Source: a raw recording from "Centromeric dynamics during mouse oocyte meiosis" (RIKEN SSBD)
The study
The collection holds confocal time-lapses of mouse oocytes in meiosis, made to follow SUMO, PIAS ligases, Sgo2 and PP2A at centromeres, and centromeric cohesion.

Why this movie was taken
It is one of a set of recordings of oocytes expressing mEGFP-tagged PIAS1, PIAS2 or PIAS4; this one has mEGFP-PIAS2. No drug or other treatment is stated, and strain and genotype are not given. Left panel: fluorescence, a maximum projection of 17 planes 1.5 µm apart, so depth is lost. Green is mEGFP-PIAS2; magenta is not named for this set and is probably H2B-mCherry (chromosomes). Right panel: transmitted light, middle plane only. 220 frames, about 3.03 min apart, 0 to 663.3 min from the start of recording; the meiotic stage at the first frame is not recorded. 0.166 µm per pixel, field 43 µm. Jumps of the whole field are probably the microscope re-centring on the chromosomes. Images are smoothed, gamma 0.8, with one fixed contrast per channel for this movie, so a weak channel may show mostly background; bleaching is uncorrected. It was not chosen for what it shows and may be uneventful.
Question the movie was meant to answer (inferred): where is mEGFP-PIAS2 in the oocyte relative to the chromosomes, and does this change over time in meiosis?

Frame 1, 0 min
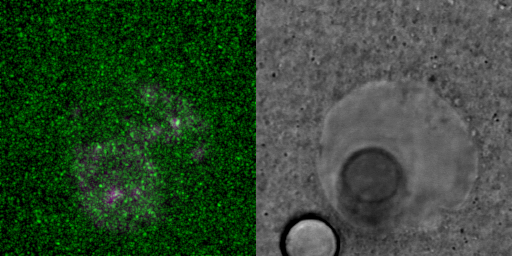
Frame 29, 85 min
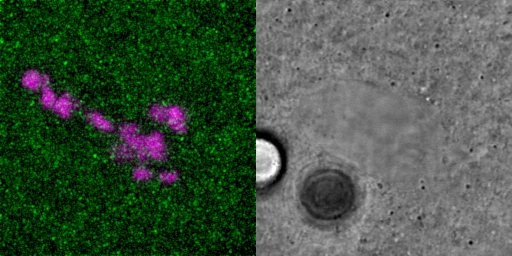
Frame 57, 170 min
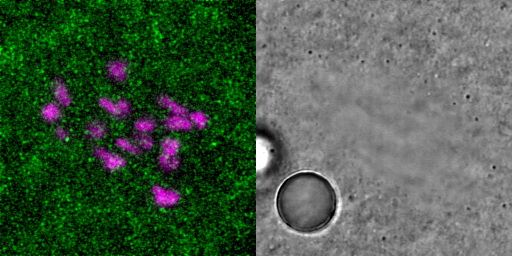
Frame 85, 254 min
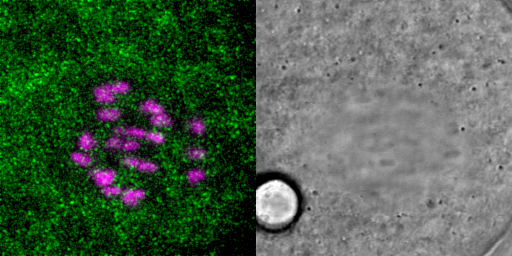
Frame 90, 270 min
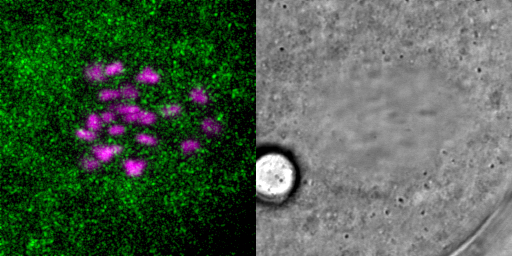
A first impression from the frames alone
MEGFP-PIAS2 leaves germinal-vesicle chromatin before the nucleolus and nuclear outline visibly break down. Seen: the PIAS2 excess over chromatin and the slight nucleoplasmic excess hold to about 24 min, fall at 27 min and are gone by 30 min. The nucleolus is intact at 30 min and dissolves at 33-36 min, and the outline fades at 33-42 min. Chromatin is condensing at this time, so H2B bleed-through would raise the signal, not remove it. Inference: either PIAS2 is released from chromatin at CDK1 onset (for example by phosphorylation), or the envelope becomes permeable minutes before it collapses optically. The summary reports the same order in one other PIAS2 oocyte. If release is active, it would end chromatin SUMO ligase activity at a defined step of meiotic resumption.

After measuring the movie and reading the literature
PIAS2 leaves the egg nucleus before it collapses
In 5 of 5 mouse egg cells measured (three with tagged PIAS2, one with PIAS1, one with PIAS4), the protein free in the nucleus half-disappears about 8-11 minutes before the nucleus visibly collapses, which fits an early leak of the nuclear envelope that was not tested directly; PIAS2 leaves the chromosomes that early in only 2 of 3 cells.

The test that would name the cause, an inert tracer in the same nucleus, cannot be run on these data. What follows separates what is seen from what is inferred.

Seen. At the start the germinal vesicle is intact and mEGFP-PIAS2 is weakly enriched on chromatin, with a smaller nucleoplasmic excess. Chromatin excess falls from 8.6 at 24 min to 4.5 at 27 min and -0.5 at 30 min, and green stops resembling H2B (correlation 0.56, 0.33, 0.07). The nucleolus is clear at 30 min and gone at 36 min, when the chromatin also contracts abruptly; the outline fades from 36 to 42 min. The first reader's order is right. Bleed-through, bleaching and saturation do not explain it.

In 5 of 5 oocytes (three PIAS2, one PIAS1, one PIAS4) nucleoplasmic signal half-disappears 7.6-10.6 min before collapse, at three mask thresholds, and it never rises first (views 10, 24, 25, 29, 30). Timing shared by three ligases points to the state of the nucleus, not to PIAS2 itself. An envelope that leaks before it visibly fails is the simplest account; I give it 70%.

Against a clean version of that account: in main and PIAS4 chromatin and nucleoplasm fall together, so release from chromatin at the same moment is possible. In L2, L3 and PIAS1 the nucleoplasm seems to go first, but the dark display clips dim pixels and exaggerates this. The rise of cytoplasmic signal is not dependable and continues long after the nucleus is empty, so degradation is only weakly excluded.

Against the first reader's broader idea of a defined release step: the offset-free chromatin contrast halves before collapse in 3 of 5 oocytes and in 2 of 3 with PIAS2 (main 10 min, L2 4 min before). In L3 it halves about 12 min after; its threads are visibly green once the nucleolus is gone. Ligase activity was never measured.

Projection and display. The maximum projection mixes chromatin with nucleoplasm above and below, so the two pools cannot be cleanly separated, and which goes first could be produced by projection and clipping. The order of loss against collapse could not: all planes go dark, and collapse is read from chromatin contraction as well as from the single transmitted plane.

Nearest known: early envelope permeabilisation in mouse oocytes (PMC11503394), in starfish oocytes (PMC7028370) and in somatic prophase (PMC8823707). New here is only live timing for PIAS proteins in five oocytes, and uneven chromatin retention. The source paper was not available. A nuclear dextran, single planes at 20-30 s and matched expression would decide.

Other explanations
Active release from chromatin at CDK1 onset: about 20%, alone or driving the loss in main; not excluded. For: main chromatin empties as fast as nucleoplasm, and chromatin retention differs between oocytes. Against: no nucleoplasmic rise (5 of 5), which needs a leak or export anyway; PIAS2 L3 threads stay green after the nucleolus is gone (frames 27-31). A rise shorter than 3 min would be missed.
Regulated export before permeabilisation: about 5%; untested.
Degradation: under 5%, but only weakly excluded. The cytoplasmic rise I first used against it is not robust: in main it is one frame (15.3 at frame 11); in the others it depends on the mask, is affected by black clipping, and goes on long after the nucleus is empty, so continuing translation could cause it.
Artefact: under 3% for the order in main, because of the calls listed under the observation.

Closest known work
Nearest: PMC11503394 (opened), review of mouse oocytes: the nuclear envelope stops acting as a barrier before its visible breakdown, by fixed immunostaining of cytoskeletal, lamin and Nup160 proteins. Same cell and principle; no PIAS passage seen and no live, minute-scale exit of a nuclear protein. It puts loss of pore checkpoint function about 4 h before breakdown, much earlier than the 8-11 min here, which is a mismatch in timing. Left as new: live timing of PIAS exit against collapse in 5 oocytes, and unequal chromatin retention.
PMC8823707 (opened): chicken DT40 prophase; GFP-NLS leaks while lamin B1 still rings the nucleus, and one cluster leaves chromatin then, though most leave at breakdown. Same order, other cell type; a search of the text for PIAS gave no passage.
PMC7028370 (opened): starfish oocytes; partial permeabilisation through disassembling pores, then rupture, lamin network persisting. Same principle, other species.
PMC4616058 (opened): SENP3, a SUMO protease in GV mouse oocytes; related pathway, different question.
PMC5814256 (opened): no passage matched. PMC4268692, PMC5222697 (abstracts only): C. elegans GEI-17/PIAS, different question.

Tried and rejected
Bleed-through, bleaching and saturation in main. Rising cytoplasm as proof of redistribution: withdrawn, not robust (baseline values in bright movies change with the mask). Nucleoplasm-before-chromatin as a general rule: narrowed; main and PIAS4 show no lag, and black clipping biases the others. Earlier lead range of 9-16 min: replaced by 7.6-10.6 min with a baseline mean and three thresholds instead of a baseline maximum. Transmitted texture ratio: uninformative (0.5-0.7). Fig1B PIAS1 L1: not counted. A check failed; a check returned nothing.

